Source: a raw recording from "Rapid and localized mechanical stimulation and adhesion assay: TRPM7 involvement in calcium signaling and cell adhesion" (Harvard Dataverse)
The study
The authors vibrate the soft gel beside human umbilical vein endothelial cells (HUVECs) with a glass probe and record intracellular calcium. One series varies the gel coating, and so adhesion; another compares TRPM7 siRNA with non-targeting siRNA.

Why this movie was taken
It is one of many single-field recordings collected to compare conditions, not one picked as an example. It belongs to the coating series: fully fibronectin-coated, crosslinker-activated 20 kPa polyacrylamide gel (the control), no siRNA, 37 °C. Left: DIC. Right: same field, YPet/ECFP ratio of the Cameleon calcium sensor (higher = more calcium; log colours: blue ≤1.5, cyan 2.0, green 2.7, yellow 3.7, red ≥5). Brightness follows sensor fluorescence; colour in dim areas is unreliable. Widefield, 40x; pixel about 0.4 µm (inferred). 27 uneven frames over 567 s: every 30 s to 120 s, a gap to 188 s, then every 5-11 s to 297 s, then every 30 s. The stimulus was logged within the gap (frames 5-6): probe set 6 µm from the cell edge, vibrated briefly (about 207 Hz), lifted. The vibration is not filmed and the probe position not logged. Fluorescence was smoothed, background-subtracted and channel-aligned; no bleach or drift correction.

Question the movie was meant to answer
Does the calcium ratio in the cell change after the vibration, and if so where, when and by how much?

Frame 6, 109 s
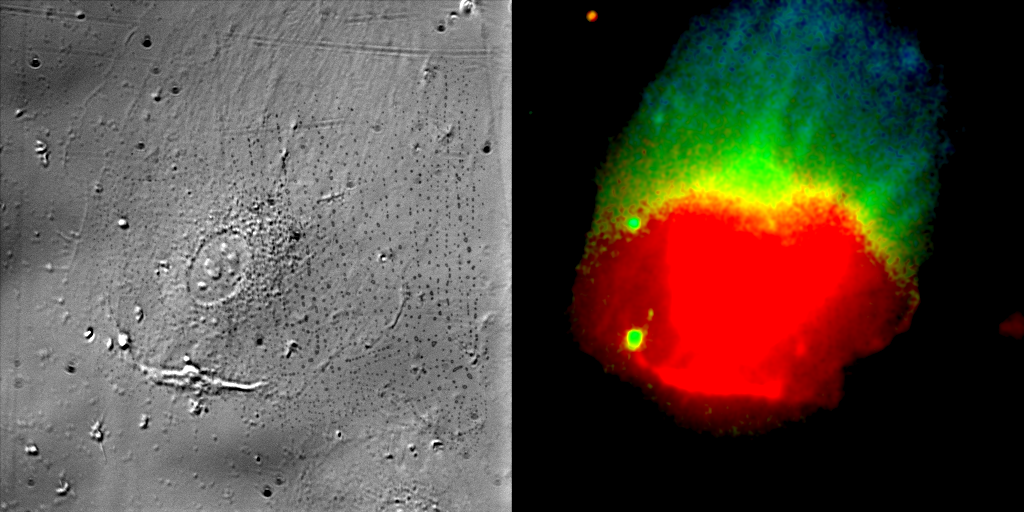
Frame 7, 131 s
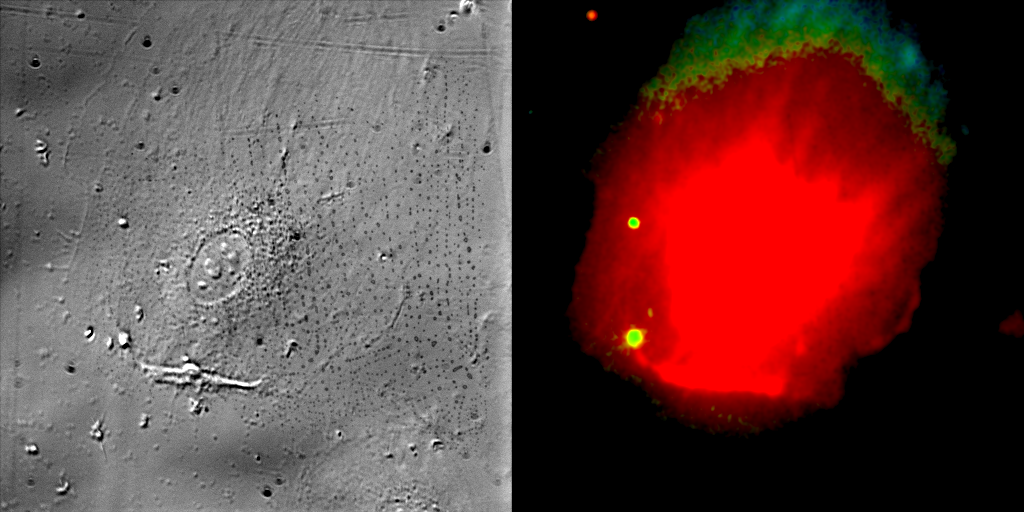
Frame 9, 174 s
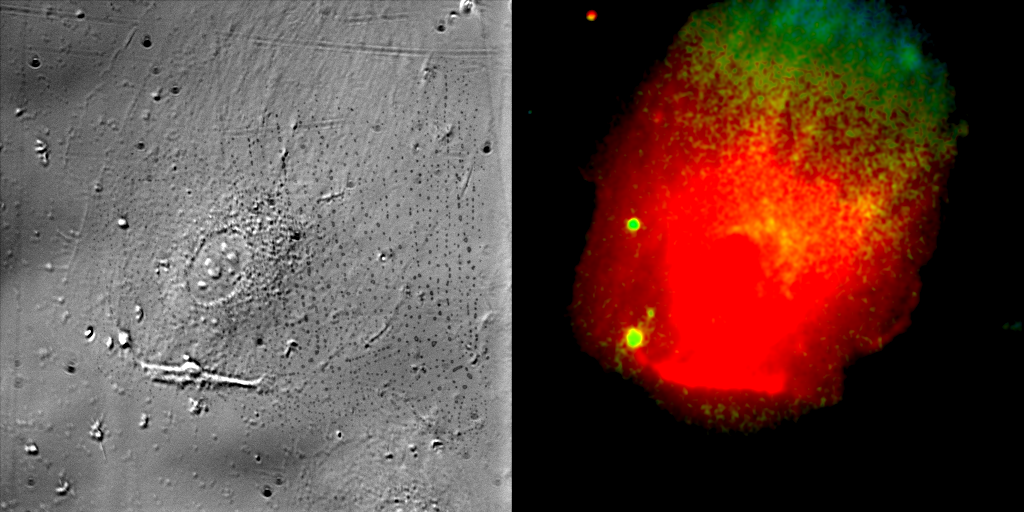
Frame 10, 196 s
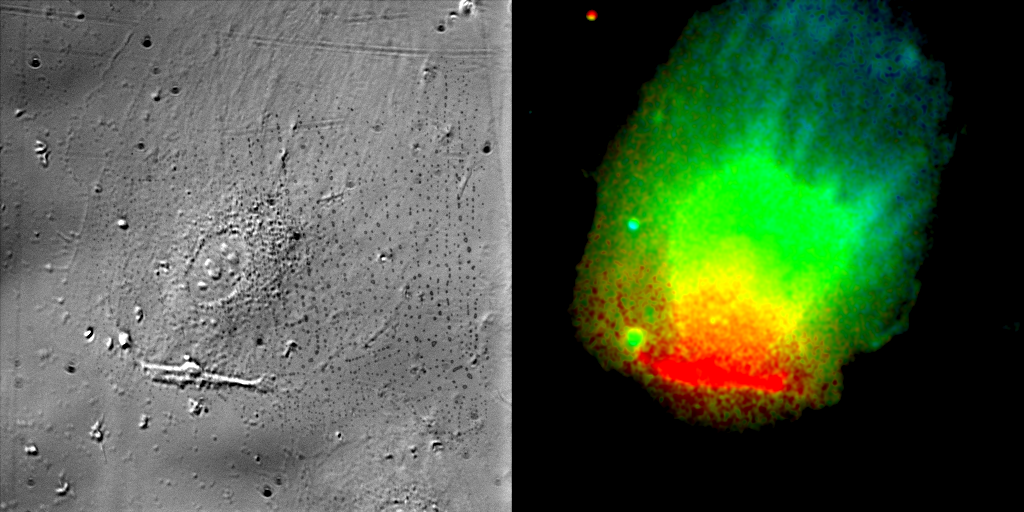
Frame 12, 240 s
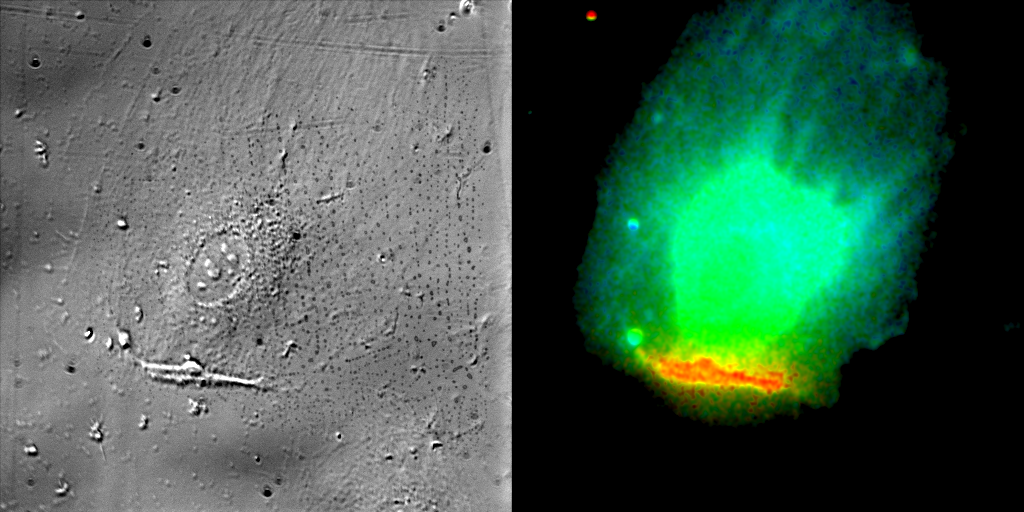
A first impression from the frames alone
A narrow calcium compartment holds for minutes beside recovered cytoplasm. Seen: the nucleus and granular cytoplasm are near rest by about 236 s logged time. The fold still reads about 4 to 4.7 and stays near 4 until about 327 s, with a steep edge toward the nucleus. The thin margin outside it is also raised. Established: free and buffered calcium would spread over this distance in seconds to tens of seconds, so a standing gradient needs continuing supply balanced by pumping. Inference: a local entry site, such as mechanosensitive or store-operated channels or a slowly sealing leak, outlasts the global wave by minutes. Altered sensor behaviour in packed cytoplasm is less likely to explain the whole pole, because the ratio later falls with little change in the fold's shape.

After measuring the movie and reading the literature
Calcium lingers at one cell's displaced edge
In one of the four fully coated cells examined, calcium fell close to rest around the nucleus within about 50 seconds of the first image after a brief gel vibration, but stayed high for roughly another 90 to 120 seconds in a strip at an edge that had shifted inward; the cause is untested.

First, the limits. This is one cell of four fully coated ones; 0 of 5 other movies show it. The tests that would identify the cause (calcium removal, blockers, an impermeant dye, separate raw channels) cannot be run on this archive.

In this cell the finding is real. Nearly the whole cell reads at the top of the colour scale after the gap. The nucleus drops to 2.41 by 236 s and 2.30-2.34 by 256-297 s, from a baseline of 2.2. The lower edge strip reads 4.15 at 236 s, 3.70 at 297 s and 4.36 at 327 s, then 3.05, 2.53 and 2.41 over the next 90 s. The pole therefore outlasts nuclear recovery by about 90-120 s. The 327 s re-rise is one frame; it is clear in three of four fold segments and about 10 um inward, and absent in the nucleus.

Artefacts do not readily explain it. The same edge was a bright rim before stimulation and read 2.1-2.2. No fold pixels are clipped from 236 s. With the rim nearly still the ratio falls close to baseline. Some checks are weaker: the brightness-based ECFP proxy rises at the inner pole but not overall in the fold, and it assumes what brightness encodes. The outer margin may be blur, and the lower right margin also stays raised.

The rim shifted about 10 um inward during the unfilmed gap, beyond its earlier creep, and the lasting calcium lies there. What moved it, and whether it was damaged, is unknown. The other responders had smaller waves and lost their edge signal within about 15-80 s. Rim movement was not measured in them and a crude DIC score does not set this cell apart, so the link to displacement rests on one cell and is confounded by response size.

Continued local supply is the best reading (inference, about 65%). A pole should otherwise disperse or be pumped out in tens of seconds, and the re-rise suggests renewed supply. Against it, the final decay at the pole takes about 30 s, three times the nuclear value, so slow local removal stays a serious rival (about 20%). The gradient length cannot settle this, because a similar length persists in the small residual at 567 s. Leak, stretch-gated channels and store-linked supply are not separable.

The source paper reports transient rises strongest near the probe and scores only the peak. The group's 2011 paper, the nearest opened, shows local and global influx-dependent responses. Prolonged entry after endothelial injury is known at whole-cell level. What is left as new is a subcellular pole outlasting the wave, once: a new case of a known kind.

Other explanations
1. Slow removal in a thin or crowded edge, without extra supply (about 20%). For: about 30 s final decay at the pole against about 10 s in the nucleus. Against: plateau of 3.7-4.15 for about 60 s and the 327 s re-rise, which is one frame.
2. Optical or packing artefact (about 6%). For: fold brightness changes and the static 19 px residual length. Against: the same bright rim read 2.11-2.19 before stimulation, and with the rim almost fixed the ratio fell 4.36 to 2.41. May explain the residual 5-10% offset after 417 s.
3. Slow sensor unbinding or clipping (about 3%). Against: nuclear sensor falls quickly; no fold clipping from 236 s; the re-rise.
4. Damaged or sealed-off cytoplasm, or altered sensor (about 6%). For: displaced edge, margin fluorescence lost. Against: near-reversible return.
5. Large response only (dose): this cell had the strongest wave of those opened, so persistence may follow response size rather than displacement. Not testable with n=1; overlaps with the supply and removal readings.

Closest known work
Nearest: PMC3203865 (opened by passages), same group, HUVECs, sensor and gel vibration. Global (80%) and local (20%) responses; EGTA abolishes most, Gd3+ and streptomycin reduce global ones, thapsigargin or U73122 leave mainly local ones. Same: calcium response strongest at the stimulated side and dependent on influx. Left as new: a pole outlasting a cell-wide wave by about 90-120 s, in one cell.
PMC3851245 (opened by passages): scraped rat aortic endothelium; initial store release, then long-lasting calcium entry through connexin hemichannels at the wound edge. Differs: whole-cell signal in tissue.
PMC10161044 (opened by passages): laser-wounded HUVECs; calcium enters at the wound, reseals within 30 s. Differs: faster and a different wound.
PMC6685976 (opened by passages): traction evokes local Piezo1 calcium flickers; not a plateau.
PMC4421034 (review, opened by passages): standing back-high calcium gradients in migrating cells; no acute stimulus.
PMC5964096 (not opened, abstract only): Dictyostelium wounds close in 2-4 s.

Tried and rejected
Clipping: none in the fold from 236 s. Drift: about 2 px or less. Fold brightness or thickness as the main cause: pre-stimulus rim was normal. Gross sensor loss: none outside the pole; pole-box brightness fell by about a third (5341 to 3538), partly because pixels saturate during the wave and the margin retracts.
Raw-data handling: widefield sums over cell height, smoothing is sigma 1.5 px, and background is subtracted per frame. These can blur the boundary, raise the dim outer margin and lengthen the gradient; they would not make a bright, unclipped fold fall from 4.36 to 2.41 with the rim nearly still. The unfilmed gap hides the rim movement, and 30 s sampling after 297 s leaves the re-rise as one frame.
Not accepted: the outside margin as an independent compartment; the length and diffusion estimate as proof of supply; a damage claim; an association with displacement across cells (not measured in the others, crude DIC score does not separate them). An exponential fit in a check was lost to the print limit and replaced by half and 1/e distances. Two uncoated movies were not opened (limit of five). The last search was refused at the limit.

